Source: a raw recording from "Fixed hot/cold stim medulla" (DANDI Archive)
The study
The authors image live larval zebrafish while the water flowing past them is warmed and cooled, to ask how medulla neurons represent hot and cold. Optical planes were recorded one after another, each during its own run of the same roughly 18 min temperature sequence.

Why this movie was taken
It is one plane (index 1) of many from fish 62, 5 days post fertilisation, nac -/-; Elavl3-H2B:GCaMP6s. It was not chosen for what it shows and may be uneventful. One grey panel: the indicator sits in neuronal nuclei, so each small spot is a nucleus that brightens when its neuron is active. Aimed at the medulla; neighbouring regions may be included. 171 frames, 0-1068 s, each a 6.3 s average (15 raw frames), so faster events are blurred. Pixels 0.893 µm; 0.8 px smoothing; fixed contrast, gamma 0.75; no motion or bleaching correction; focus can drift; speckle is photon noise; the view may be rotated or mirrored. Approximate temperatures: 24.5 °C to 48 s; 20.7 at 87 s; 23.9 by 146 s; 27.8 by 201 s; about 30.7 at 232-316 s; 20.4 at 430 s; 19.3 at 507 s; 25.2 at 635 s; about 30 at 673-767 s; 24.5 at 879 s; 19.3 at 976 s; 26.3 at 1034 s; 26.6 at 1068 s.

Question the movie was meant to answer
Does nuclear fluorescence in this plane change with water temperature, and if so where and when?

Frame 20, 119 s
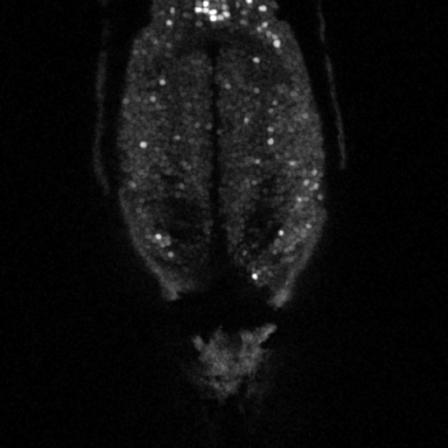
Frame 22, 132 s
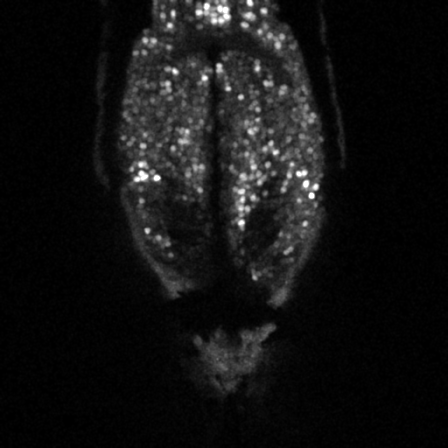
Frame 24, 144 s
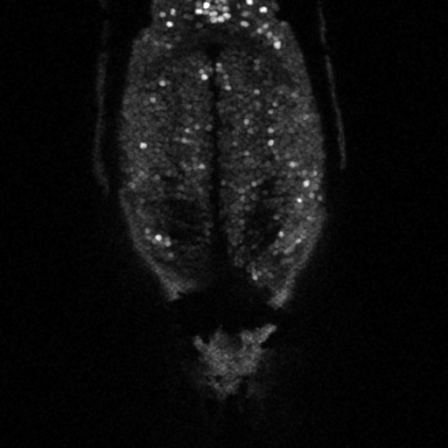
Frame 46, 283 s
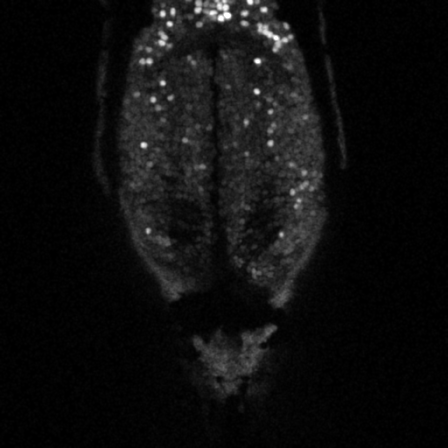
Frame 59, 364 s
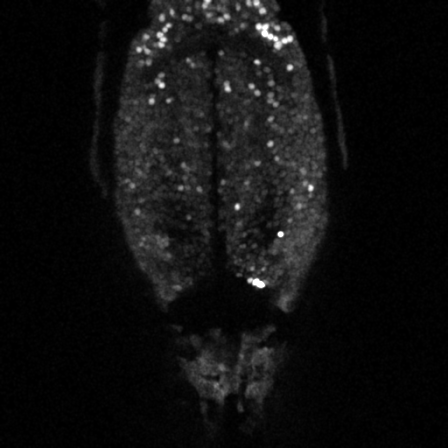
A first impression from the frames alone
Cold-phase neurons depend on the direction of temperature change, with the same hysteresis in three cycles. Frames: the same nuclei are bright in all three coolings (50-101, 377-515, 905-986 s) and stay bright while the water is held near 19-20 °C. They collapse within about 20 s of rewarming, at water temperatures colder than those at which they were intense on the way down. The third response looks as strong as the first, so there is no obvious habituation. Known: cold and cooling signals are usually described as tonic, phasic or mixed; a tonic cold cell should still fire at 21 °C while warming. Inference: a cool drive is vetoed by a warming signal, or the state is latched until heating resets it. A compact, touching, synchronous trio might also share input, lineage or coupling.

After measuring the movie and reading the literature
Cold-active brainstem neurons switch off early during rewarming
In one fish larva, a trio of cold-active hindbrain neurons lit up at about 23-25 °C as the water cooled and went dark at about 20-22 °C as it rewarmed, by an amount that differed between cycles (about 1 to 4 °C), which fits ordinary adapting cold neurons but could partly reflect a lagging temperature record.

Do a trio of medullary nuclei and their partners remember which way temperature is moving? The decisive tests, small warming steps in the cold and a raw sensor trace, are not in the data, so the mechanism is inference.

What is seen: in 3 of 3 trio nuclei and 3 of 3 cycles, the cells light at a warmer temperature on cooling than that at which they are lost on rewarming; 8 of 10 early nuclei do so in every cycle. But it is not the same each time: the trio's gap is about 1 °C in cycle 1, 4.3 °C in cycle 2, and 3.3 °C or about 1.2 °C in cycle 3, depending on which onset is used. Across 94 cold nuclei, brighter-on-cooling counts are 44, 84 and 83, so cycle 1 shows no population effect.

Could imaging or processing produce it? The plane moves with temperature and has its own history, which inflates population comparisons: limiting frames to one focus state lowers the counts to 43, 76 and 69. It does not explain the trio's OFF, when focus is still cold-like and the static pattern intact. Averaging over 6.3 s blurs each crossing by a few seconds, about 0.3-0.6 °C at these ramps, comparable with part of the cycle 1 gap but not with cycle 2. Saturation makes measured onsets early and offsets late. The caption temperature is piecewise and its first cooling start varies by up to 16 s between runs, so cycle 1 is weakest.

Three statements fail: the trio dips in the cold hold; it goes dark at 888-902 s while still cooling, so heating is not required; and equal strength is unreadable. The dropouts involve only 13 of 67 and 7 of 81 active cold nuclei. The focus pattern is unchanged at 902 s (0.956) but is somewhat altered just after 487 s (0.89 at 493 s), so the second is less secure.

An adapting cold neuron predicts held-out cycles better than temperature alone or a warming veto in 10 of 10 nuclei and better than one shifted temperature in 9 of 10; in one trio nucleus the shift wins. A common 14 s lead removes about half the spread, so instrument lag remains a real contributor.

In other movies, pooled asymmetry appears in 4 of 5, and not in fish 95; there I did not correct focus. Cold signals excited by cooling and quietened by warming, and with transient and sustained parts, are known in insects. What is left as new is the place.

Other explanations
1. Lag of the temperature record or its approximate breakpoints, with cells reading temperature alone: about 23% as main cause. For: one 14 s lead cuts the trio's crossing spread from about 1.6 to 0.7-0.8 °C; wins in 1 of 10 nuclei; first-cooling start differs by up to 16 s between captions of near-identical runs (33-49 s). Against: loses in 9 of 10; preferred leads differ within the plane (-2, 10-20, 36 s). A common lag plus different slow dynamics is not excluded. The warm cells I hoped would bound the lag were too few and scattered (8-32 per movie).
2. Warming veto: about 5%. Worse than the adapting model in 10 of 10 nuclei and than a plain shift in 9 of 10; trio nuclei can go off without warming. A veto on top of adaptation is untested.
3. Latch reset only by heating: about 2%. Contradicted by 3 of 3 trio nuclei going off while cooling.
4. Nuclei leaving the plane: about 5%. Focus moves, but after the OFF; small axial shifts below my index remain possible.
5. Slow calcium decay: wrong sign for an early OFF.
6. Trio lineage or coupling: cannot be judged at 6.3 s; similar timing across the midline favours shared drive, as inference.

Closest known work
Nearest opened: PMC4843090 (passages), insect review: cold receptors 'excited by cooling and inhibited by warming', with cold, warm and cold-warm projection neurons. Same: direction-dependent cold signal with no separate veto needed. Differs: insects, peripheral receptors and antennal lobe.
PMC10624821 (passages; abstract), Drosophila: reports persistent calcium depending on absolute temperature and transient responses to cooling in cold receptors, and transient plus steady-state responses in larval cold cells. Differs: fly; its second-order ON responses ignore direction of change.
PMC10770330 (passages), C. elegans ASH and rapid cooling. Differs: sensory neuron, fast cooling.
PMC4851551: abstract only, fly larval cool cells.
Two guessed ids were not in the open collection; nothing rests on them.
Left as new: only the place, a few nuclei on both sides of a zebrafish medulla plane under slow ramps.

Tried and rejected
Focus as cause of OFF. Warming veto (10 of 10 nuclei against). Latch. Same hysteresis in every cycle. Single lag as full account (9 of 10 against), kept as contributor. Population-wide dropouts (only 13 of 67 and 7 of 81) and protocol-locked dropouts. Equal amplitude (saturated). Template-selected cells in other movies are circular for shape; only temperature-selected counts are used.

